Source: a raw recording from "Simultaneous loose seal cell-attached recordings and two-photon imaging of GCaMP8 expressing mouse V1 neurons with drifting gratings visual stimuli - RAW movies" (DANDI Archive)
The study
The authors express jGCaMP8 calcium sensors by AAV (synapsin promoter) in layer 2/3 of mouse primary visual cortex, and combine two-photon imaging with loose-seal recording of one neuron's action potentials, to test how quickly and reliably fluorescence reports firing.

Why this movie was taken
It is one of many such recordings, not chosen for what it shows. The mouse is lightly anaesthetised; the sensor is jGCaMP8f (brighter when calcium rises), in cell bodies and neuropil about 138 µm deep. Top panel: fluorescence. Bottom panel: dF/F of the same field against each pixel's 25th percentile in this clip, black -11.1% to white +66.4%. The pipette-recorded putative pyramidal neuron is about 47% from the left and 52% from the top of each panel. Full-field gratings (1 Hz) drift at 1.8-3.8 s (270 deg), 5.8-7.8 (315), 9.8-11.8 (225), 13.8-15.8 (90), 17.8-19.8 (45), 21.8-23.8 (225), 25.8-27.8 (135) and 29.8-31.8 (90). Excerpt of 32.8 s, 201 frames; 20 raw frames (122 Hz) averaged per frame, about 0.16 s each, so faster changes are blurred. Pixels 0.42 µm. Smoothed; no motion or bleaching correction; the picture may be rotated or mirrored.

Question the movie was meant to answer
Does fluorescence change in the recorded neuron, other cell bodies or neuropil, and how does any change relate in time to the gratings?

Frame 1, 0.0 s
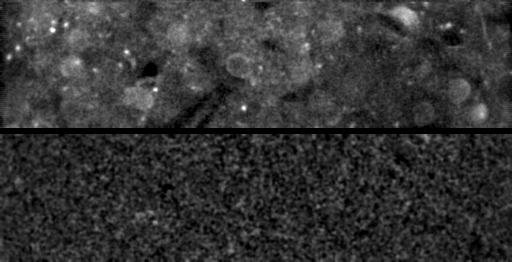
Layer 2/3 of visual cortex is a dense mesh of axons, dendrites and synapses (neuropil) with pyramidal cells and interneurons embedded in it. When a neuron spikes, voltage-gated channels admit calcium, which binds jGCaMP8f and brightens it; pumps and buffers then clear the calcium, and in other work this sensor decays within a few hundred milliseconds or less. Many mouse V1 neurons fire preferentially to particular orientations or directions, so the gratings will test which cells respond, while the pipette supplies spike timing for one of them.

That recorded neuron shows as a ring, its sensor in the cytoplasm around a dim nucleus. Some neighbours look evenly filled, perhaps because sensor has entered the nucleus or the optical plane grazes the cell. Rounded sensor-free gaps are probably blood vessels, while the paired dark bands slanting up to the recorded cell are most likely the recording pipette, which carries no sensor.

No grating is on until 1.8 s, and the network looks quiet: dF/F is mostly fine noise near baseline, with no ring-shaped rise at the recorded neuron. A faint rise beside the filled soma next to a dark gap could be weak activity or slight tissue movement. Resting brightness reflects expression as well as calcium, so bright cells need not be firing.

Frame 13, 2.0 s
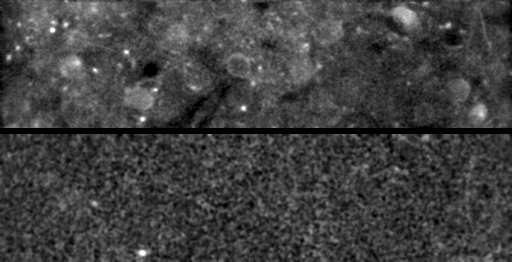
Before the grating, activity is sparse and confined to small structures in the neuropil. Short, elongated spots brighten at about 0.7 and 1.0 s to the upper right of the recorded neuron and are gone by the next view about 0.3 s later. Brief local calcium entry into boutons, spines or short stretches of dendrite would fit, and the sensor clears fast enough to follow it.

By 2.0 s, about 0.2 s after the grating starts, dF/F has lifted slightly across much of the neuropil, as expected if visual input is driving many axons and dendrites below resolution. A punctum just below the filled soma brightens strongly, and a weaker one lights beside a soma further left. Spontaneous flashes came earlier, so one coincidence does not show that the grating caused these.

The recorded neuron still shows no clear ring-shaped rise. Towards the right, a faint ring-shaped soma fades and thin outlines sharpen, so tissue movement probably contributes there.

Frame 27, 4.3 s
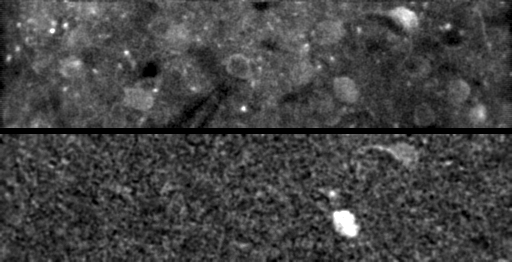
The grating engages a cell next to the recorded neuron, while the largest calcium rise comes only after the stimulus ends. The soma just to the left of the recorded neuron fires twice: dF/F peaks at about 30% at 2.3 s, falls by 2.6 s, peaks again at about 37% at 2.9-3.0 s and is near baseline by 3.6 s. That fits visually driven spiking with fast clearance. The peaks are about 0.65 s apart, shorter than the grating's 1 s cycle, so one response per cycle does not describe them. The neuropil lift is greatest in the first half-second and wanes before offset, which also fits visual drive. The punctum below the filled soma is dim by 2.5 s.

At 4.1 s, 0.3 s after offset, a nearly invisible soma to the right begins to brighten, and at 4.3 s its body reaches the dF/F ceiling, as a burst of spikes would produce. The bright upper-right soma and its curved process, probably a dendrite, jump to about 26% at 4.3 s, and neuropil rises across the field. The tissue does not shift at that moment, so calcium is the likelier cause. This could be an offset response or a spontaneous network event. The punctum beside the bursting soma may be its neurite or another cell's bouton. The recorded neuron still shows no clear ring-shaped rise.

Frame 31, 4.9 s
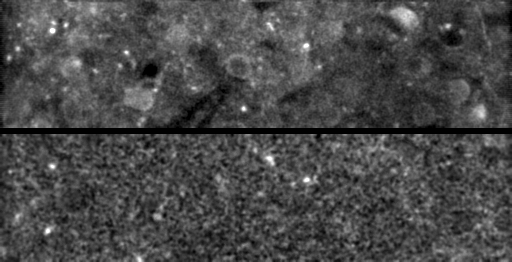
The cell that fired after the grating is clearing its calcium, but the network around it stays active with no stimulus on. The soma falls from the dF/F ceiling to about 30% within 0.16 s and stays only modestly above the raised neuropil by 4.8 s, as expected if its burst stopped and pumps and buffers removed calcium while the fast sensor released it. The clipped peak prevents a true decay time. The nearby punctum fades with it, which fits a shared neurite but does not prove one. The upper-right soma fades more slowly, over about half a second.

Meanwhile diffuse neuropil dF/F climbs to about 7-8% at 4.6-4.9 s, more than during the grating, and roughly 18 separate boutons or dendritic segments are lit at a time. At 4.6-4.8 s a thin, beaded neurite brightens beside the filled soma at the far right; at 4.9 s puncta flash above the recorded neuron and on the left. No grating is on, so this is probably a spontaneous network fluctuation, though a prolonged offset response is possible. The recorded neuron shows no clear ring-shaped rise beyond the surrounding neuropil.

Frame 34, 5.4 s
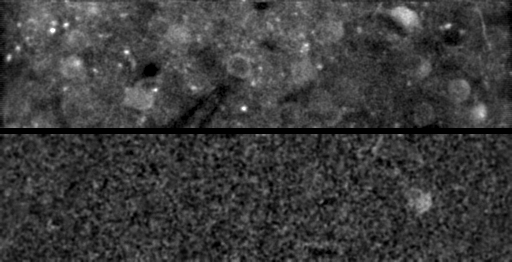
A second neuron on the right fires as the network fluctuation comes to an end, with no grating on since 3.8 s and the next not due until 5.8 s. Its faint, ring-shaped soma rises weakly at 5.1 s, exceeds the dF/F scale on one side at 5.2 s and is down to a modest rise by 5.4 s. This fast rise and fall fits a brief burst of spikes admitting calcium, followed by clearance. The brightest side may be thicker cytoplasm beside the nucleus, and a faint extension from the soma at 5.2 s is probably a dendrite sharing the signal. A burst this long after stimulus offset makes spontaneous firing a more plausible explanation for the 4.3 s event too.

The puncta above the recorded neuron persist to 5.1 s, then fade, and another flashes nearer the active soma only at 5.1 s. Diffuse neuropil dF/F then collapses from about 7% to 2% within 0.16 s, at 5.4 s, and the scattered puncta vanish together, so the shared input probably stopped abruptly. The recorded neuron shows no clear rise.

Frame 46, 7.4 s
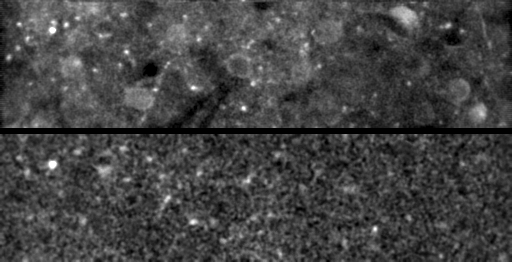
The neuropil becomes broadly active late in the second grating, about 1.6 s after it starts, with no matching wave at onset. The right-hand soma's spontaneous calcium rise has nearly cleared by 5.7 s, and dF/F stays quiet through 6.1-6.9 s apart from a few puncta. Separate puncta flash on the right at 7.1 s; by 7.4 s many spots and a short neurite are bright across the left and centre, over a diffuse rise. Many axons and dendrites were probably recruited together by shared input, perhaps visual drive riding on network fluctuations of light anaesthesia. A focus shift may sharpen some puncta, but the brightest one below the recorded neuron hardly changes, which argues against movement alone.

One punctum far to the right of the recorded neuron is lit at 6.4-6.6 s and again continuously from 7.0 s. Its two bouts start only about 0.65 s apart, so they fit poorly with 1 Hz modulation by the grating. The recorded neuron still shows no clear ring-shaped rise, so this activity does not reveal its own firing.

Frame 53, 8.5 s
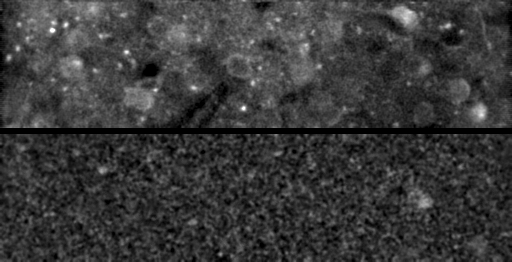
The neuropil surge ends shortly after grating offset (7.8 s), and a second, briefer one then recruits a right-hand neuron. Many boutons or dendritic segments are still lit at 7.5 s; at 7.7-7.9 s the signal narrows to fewer, strong puncta, and at 8.0 s almost all are at baseline. Puncta return at 8.2 s, and about 20 are lit at 8.4 s, then almost all are gone at 8.5 s.

The ring-shaped soma on the right, the one that burst at 5.2 s, follows the same course: a faint rise at 8.2 s, a strong one at 8.4 s and mostly cleared by 8.5 s. A fainter extension lights with it, probably a proximal dendrite, which fits a brief spike burst. Its coincidence with the puncta suggests that a shared network fluctuation drove it. It comes 0.6 s after offset, but its earlier burst came 1.4 s after, so spontaneous firing fits better than a timed offset response.

The bright filled soma at the lower right rises from 7.5-7.7 s, peaks at about 30% at 7.9 s and stays modestly raised, probably from firing, though a focus shift could contribute. The recorded neuron shows no clear rise.

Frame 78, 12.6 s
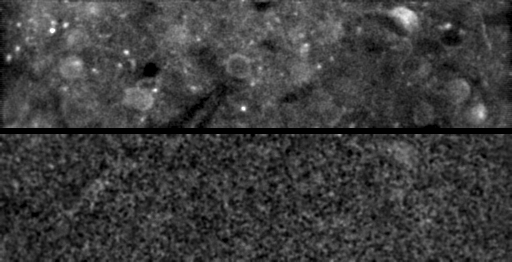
The neuropil activates broadly with no grating on, so these synchronous surges do not need visual drive. From 8.9 s, 0.9 s before the third grating, boutons or dendritic segments flash across the field; about 30 are lit at 9.2 s and again at 9.7 s, several beyond the dF/F scale. The bright punctum below the recorded neuron barely changes, arguing against a focus shift alone. The late surge at 7.4 s may therefore also have been mostly spontaneous, perhaps a network fluctuation under light anaesthesia. Sites just beside the recorded neuron, to its left and lower right, join both surges.

The surge is still strong as the 225 deg grating starts at 9.8 s, then dies away within about half a second, and no widespread response replaces it; paired dark and bright edges at 10.2-10.5 s indicate tissue movement. At 11.8-12.0 s a short neurite flashes beside the left dark gap. At 12.3 s, after offset, a structure at the tissue edge on the left flashes and the right-hand soma that burst at 4.3 s rises weakly. At 12.5-12.6 s the bright upper-right soma rises modestly, probably from a few spikes. In the same two views a faint band appears in the left-hand neuropil and then in a stretch about 35 µm further on, either two neurites in turn or something moving out of focus. The recorded neuron shows no clear rise.

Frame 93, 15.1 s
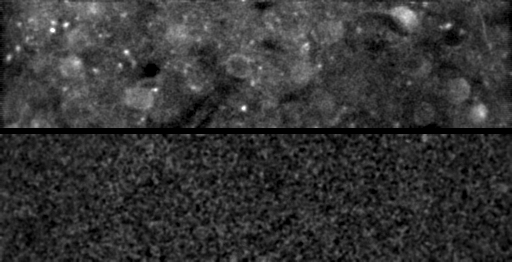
A right-hand neuron fires strongly between gratings, its third burst after those at 5.2 and 8.4 s. The soma begins to rise at 13.0 s and at 13.1 s, 1.3 s after the last offset and 0.7 s before the next onset, exceeds the dF/F scale, except for a dimmer patch that is probably the nucleus. A thin process ending in a bright spot lights with it, probably a dendrite or axon carrying spike-driven calcium, and its spread along one cell's outline rules out tissue movement as the main cause. By 13.4 s only a weak somatic rise remains.

Boutons or dendritic segments across the field then flash together from 13.6 s, starting before the 90 deg grating comes on at 13.8 s, so this is a spontaneous network event. The sites beside the recorded neuron that joined the 9.2 s surge take part again, and the one to its lower right is already faintly lit at 13.4 s. The volley fades by 14.1 s.

The rest of the grating brings no broad response, and neuropil dF/F sinks slightly below its level before the grating. Two puncta to the upper right of the recorded neuron flash together at 14.4 s; the same pair lit together at 1.0, 4.9 and 11.5 s without relation to the gratings, so they may belong to one axon. The recorded neuron shows no clear rise.

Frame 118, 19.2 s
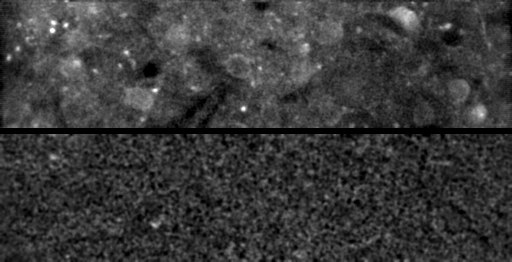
The local network stays quiet from the end of the 90 deg grating onward: no soma bursts, no neuropil surge develops, and only isolated boutons or dendritic segments become active. Just after offset, at 15.9 s, a punctum at the far left and both members of the left-hand bright pair flash. In the gap, the pair of puncta to the upper right of the recorded neuron lights at 16.6 s, the far-left punctum again at 16.9 s, and one of the bright pair at 17.4 s.

The other member of the bright pair exceeds the dF/F scale at 17.7 s, as the 45 deg grating is only about to start, and does so again at 18.7 s, with a rise at 18.5 s. At 17.9 s two puncta among the right-hand cells rise sharply and are gone in the next view. By 19.2 s only weak spots remain. Different sites taking turns suggests separate, brief calcium entries, probably in different axons or dendrites, rather than one shared volley. The 1 s interval in the bright pair matches the grating's cycle, but its first flash came too early for vision and it also flashes between gratings, so spontaneous activity fits as well.

A thin streak near the right-hand gap at 19.2 s may be movement. The recorded neuron shows no clear ring-shaped rise.

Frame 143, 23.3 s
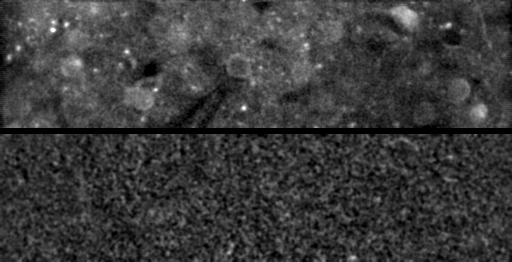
The network is nearly silent from the end of the 45 deg grating through the gap, then a few individual neurites become active during the second 225 deg grating. The weak puncta of 19.2 s are near baseline by 19.8 s. In the gap, one punctum beside the left-hand soma flashes at 20.8 s, but no soma bursts and no broad surge appears.

At 21.8 s, just as the grating starts, a faint slanting band rises in the left-hand neuropil; at 22.0 s it is gone and a second stretch about 35 µm further on is lit instead. Much the same sequence, along what looks like the same path, occurred at 12.5-12.6 s without a grating, so vision is an unlikely cause. A shift of roughly 200 µm/s is far slower than a spike invading a dendrite. Two neurites lighting in turn, or something moving out of focus, perhaps along a capillary, are both possible.

The left-hand bright pair is faintly active at 22.0 s; its upper member flashes at 22.6 s, its lower one at 22.8 s, and both clear by 23.3 s. Both have also flashed between gratings, so this need not be visual drive. Thin arcs along the upper-right soma and nearby gap at 23.3 s suggest tissue movement. The recorded neuron shows no clear rise.

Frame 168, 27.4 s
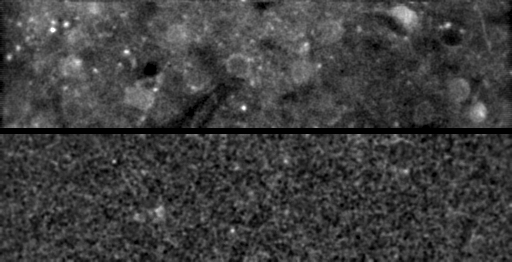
The local network stays quiet through the gap after the second 225 deg grating, then diffuse neuropil activity rises during the 135 deg grating. Neuropil dF/F climbs by about 5-6% within 0.6 s of onset (25.8 s) and is still raised at 27.4 s, while no soma bursts. That time course fits visual drive spread over many fine axons and dendrites better than the brief volleys seen earlier do, but spontaneous surges have reached a similar size, so one presentation cannot settle it.

Individual sites are active both before and during the grating. At 25.3-25.4 s a faint straight segment to the upper right of the recorded neuron lights, probably a dendrite, and at 25.6 s a punctum flashes beside the left-hand soma, both without visual drive. A small patch left of the upper-right soma rises at 26.1 s, a short neurite beside the recorded neuron at 26.2 s, a far-left punctum at 26.4 s and a cluster below the recorded neuron at 26.6 s. By 26.7 s short streaks light below the upper-right soma and a neurite brightens beside the filled soma at the lower right; by 27.4 s sites between the left dark gap and the filled soma below it take over.

The arc on the upper-right soma persists from 23.3 s, too long for one fast transient, which favours tissue displacement. The recorded neuron shows no clear rise.

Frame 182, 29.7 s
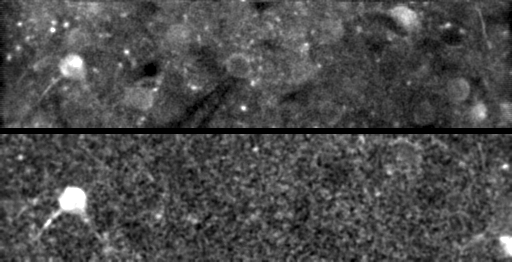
Cell bodies fire one after another just before the last grating. As the 135 deg grating ends, a few puncta near the recorded neuron are active at 27.7 s, and the neuropil drops to near its earlier level by 28.0 s, soon after offset. At 28.5 s, 0.7 s after offset, the nearly invisible right-hand soma that burst at 4.3 s brightens sharply, then is only faint by 28.9 s, as expected for a brief spike burst.

At 29.5 s the bright upper-right soma flashes across its whole body, with a process on its left and another running downward, which marks it as a firing neuron rather than a moving edge. A cell at the lower-right edge starts to rise in the same view, and diffuse neuropil dF/F jumps by about 5%. At 29.7 s the upper-right soma has already fallen, the edge cell is brighter, and a left-hand soma goes from baseline to beyond the dF/F scale. Two processes light with it, probably dendrites in which back-propagating spikes admit calcium. All this precedes the grating at 29.8 s, so a spontaneous network fluctuation probably recruited these cells in quick succession. The recorded neuron shows no clear rise.

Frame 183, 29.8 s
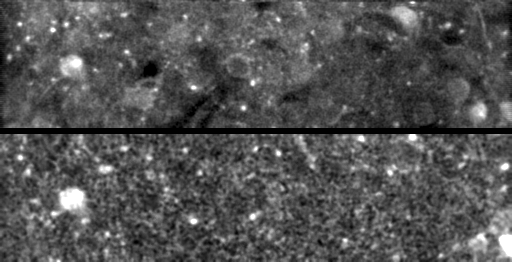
The network event now spreads to many boutons or dendritic segments across the field, much like the volleys at 9.2 and 13.8 s. Cell bodies and diffuse neuropil had been rising together since 29.5 s; now about 65 puncta are lit at once, including the recurrently active one to the lower right of the recorded neuron, a short neurite lights above it, and neuropil dF/F peaks near 12%. The bright punctum below the recorded neuron barely changes, which argues against a focus shift alone. The 90 deg grating is only just starting, too early for a visual response, so a spontaneous fluctuation is more likely.

The left-hand soma remains very bright while its two processes fade to a few spots. Thin dendrites are expected to clear calcium faster than a soma because they have more membrane per volume, though the clipped soma hides any early decline. The lower-right edge cell stays beyond the dF/F scale, and the filled soma beside it rises partially. The recorded neuron shows no clear rise.

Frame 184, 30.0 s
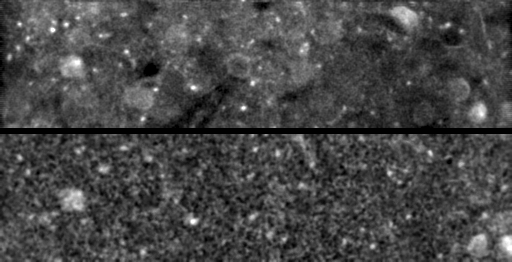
The network event is already ending as the 90 deg grating begins: most boutons or dendritic segments that flashed at 29.8 s dim within about 0.16 s, including the recurrently active one to the lower right of the recorded neuron. The left-hand soma falls from beyond the dF/F scale to a moderate, patchy rise and its processes are almost gone, as expected if its burst has stopped and calcium is being extruded and buffered.

Clearance is not uniform. The lower-right edge cell is smaller in dF/F but still strong, while the filled soma beside it now rises across most of its body. That cell may be firing slightly later, although several cell outlines sharpen at the same time, so a small focus shift could contribute. One punctum to the left of the recorded neuron also stays bright.

About 0.2 s into the grating, no broad visual response has replaced the spontaneous event. The recorded neuron's ring looks crisper, but without a matching rise in dF/F.

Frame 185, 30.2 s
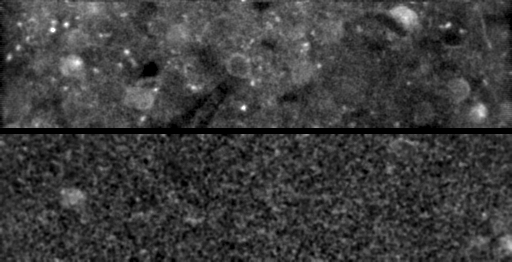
The network event is almost over: boutons or dendritic segments have returned to near baseline within about 0.4 s of their shared flash, and only cell bodies still hold calcium. The left-hand soma has dropped again to a weak, patchy rise, and the lower-right edge cell is fading too. Somata outlasting the fine processes fits their slower clearance, although a few late spikes could also prolong the signal.

The filled soma beside the edge cell falls from a clear rise to near baseline in about 0.16 s. A brief, slightly delayed burst fits, but a focus shift still cannot be excluded: some soma outlines change, and an arc returns along the upper-right soma. The bright punctum below the recorded neuron persists, so lost focus alone is unlikely to explain the field-wide quiet.

About 0.4 s into the 90 deg grating, enough time for visual input to arrive, no broad response is visible. The recorded neuron shows no clear rise.

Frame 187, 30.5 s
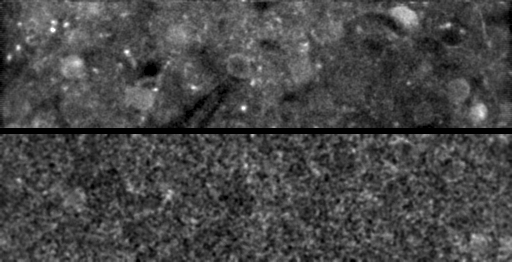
As the cell bodies finish clearing calcium from the spontaneous event, diffuse neuropil activity rises across the field during the 90 deg grating. Neuropil dF/F goes from about 2% at 30.2 s to 6-7% at 30.3-30.5 s, 0.5-0.7 s after onset, without a volley of bright puncta and without a somatic burst. The delay allows visual drive through many fine axons and dendrites, but a rebound of the fluctuation that has just ended is equally possible, and the first 90 deg grating brought no such rise. The bright punctum below the recorded neuron does not brighten with it, so the cause is not a general gain in signal, though the gaps and cell outlines change shape slightly and a small focus shift may add to it.

The left-hand soma declines gradually to a trace by 30.5 s. The lower-right edge cell still holds a clear rise at 30.3 s and a smaller one at 30.5 s, so its last spikes probably came later or its calcium load was larger. The filled soma beside it keeps only a weak, patchy rise. A short neurite between the left dark gap and the filled soma below lights at 30.3 s, brightest at its lower end, and higher up by 30.5 s; local calcium entry or the focus shift could explain it. The recorded neuron shows no rise beyond its surroundings.

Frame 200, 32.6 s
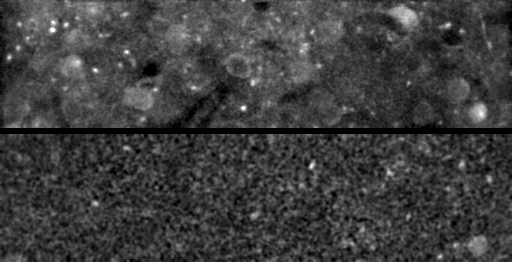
The diffuse neuropil rise lasts through the 90 deg grating and ends shortly after it. Neuropil dF/F stays at about 5-7% from 30.5 to 32.1 s, then falls to about 3% by 32.5 s, after offset at 31.8 s. A rise that holds for most of a grating fits visual drive, but the spontaneous event just before it and the lack of such a rise in the first 90 deg grating leave this uncertain. No volley of puncta or strong somatic burst accompanies it, and the left-hand soma clears its last calcium by about 31.0 s.

Weak streaks near the recorded neuron at 30.8 and 31.5 s may be small inputs or tissue movement. The lower punctum of the left-hand bright pair rises at 31.0-31.2 s, fades, then flashes strongly at 32.0 s, 0.2 s after offset, and is gone by 32.3 s; an offset response or spontaneous activity could explain it.

The filled lower-right soma rises modestly at 31.5-31.6 s and again from 32.1 s, strongest at 32.5 s. From 32.3 s several puncta light on the right and by 32.6 s others join, including the recurrently active one to the lower right of the recorded neuron. Modest spiking and renewed spontaneous input fit, but sharper structures below the upper-right soma suggest focus contributes. The recorded neuron still shows no clear rise.

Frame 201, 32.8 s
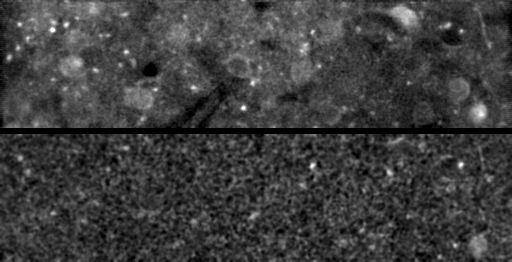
The late activity is breaking up into separate sites rather than growing into another network-wide volley. The bouton or dendritic segment beside the left-hand soma returns to near baseline within about 0.16 s, and the recurrently active site near the recorded neuron stays weak. Two puncta to the upper right of the recorded neuron persist, while one beside the right-hand dark gap strengthens. The filled lower-right soma keeps a modest rise. Residual calcium would fit, but the process by the upper-right soma, a thin neurite at the far right and a neighbouring soma's rim all sharpen together, so a focus shift probably contributes.

The recorded neuron shows no clear rise at any point in the clip, and the pipette detected no action potentials from it, so its flat fluorescence agrees with a silent cell. Across the clip, the clearest somatic bursts and neuropil volleys mostly came between or around gratings, so spontaneous activity explains them better than consistent visual drive. Slower neuropil rises did track the first, 135 deg and last gratings, but not the others. Two 225 deg and two 90 deg presentations are too few to establish tuning, and the two 90 deg ones already disagree.

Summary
Spikes and synaptic input admit calcium into layer 2/3 neurons, jGCaMP8f brightens, and clearance plus fast unbinding dims it again. A soma beside the recorded neuron rose at 2.3 and 2.9-3.0 s, during the first grating. One right-hand soma burst at 4.3 and 28.5 s and another at 5.2, 8.4 and 13.1 s, all between gratings, each mostly clearing within a few tenths of a second. Many boutons or dendritic segments flashed together at 7.4-7.9 s, late in a grating, but similar volleys came at 8.4, 8.9-9.8 and 13.6-13.9 s, between gratings or starting before onset, and a diffuse neuropil surge filled the gap at 4.3-5.2 s. From about 15 to 25 s only isolated sites were active. Just before the last grating the upper-right soma and a lower-right edge cell fired at 29.5 s as neuropil rose, a left-hand soma and its processes followed at 29.7 s, and puncta across the neuropil at 29.8 s. The puncta faded by 30.2 s, the somata later. Shared spontaneous fluctuations under light anaesthesia probably explain these volleys; in other work anaesthesia raises spontaneous correlations in mouse V1 (PMC4338011). Small tissue shifts, under half a pixel in the image plane, complicate weak rises.

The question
Partly. Fluorescence clearly changes in other cell bodies (2.3-3.0, 4.3, 5.2, 8.4, 13.1, 28.5, 29.5-30.2 s) and in neuropil (4.3-5.2, 7.4-7.9, 8.9-9.8, 13.6-13.9, 29.5-30.0 s). Most of these events fall outside gratings or begin before onset. The best candidates for visual drive are the neighbouring soma at 2.3-3.0 s and diffuse neuropil rises of about 4-6% during the first (270 deg), the 135 deg and the last (90 deg) gratings. None is established: the 45, both 225 and the first 90 deg gratings brought little or no rise, so the two 90 deg trials disagree, and spontaneous surges were as large. The recorded neuron shows no rise beyond its surroundings at any time, and the pipette detected no action potentials from it, so its flat signal agrees with silence but cannot test how well the sensor reports its spikes. Too few repeats exist to judge tuning.

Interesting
1. The same sites rejoin separate volleys: puncta just left and lower right of the recorded neuron light at 7.5, 8.9-9.8, 13.6-13.9 and 29.8-30.0 s, while a pair to its upper right lights together at other times (1.0, 4.9, 14.4, 16.6, 27.7 s). They may be boutons of one axon or co-activated input groups. Recurrence is fairly certain, the cause is not. Correlate sites over long motion-corrected recordings, then trace sparsely labelled axons.

2. Before the 29.8 s volley, two somata and diffuse neuropil rise together at 29.5 s and a third soma at 29.7 s. Local cells might help recruit the volley, or all might follow a wider fluctuation; slower somatic clearance could explain the long tail. The order is visible once, so confidence in any mechanism is low. Analyse the 122 Hz frames alongside field potential recordings, and silence the somata optogenetically.

3. The bright punctum below the recorded neuron stays nearly constant through volleys. It could be autofluorescent lipofuscin, aggregated sensor or a silent bouton with high expression. Constancy is moderately certain, identity unknown. Test it with spectral imaging, uninfected tissue and strong evoked stimulation.

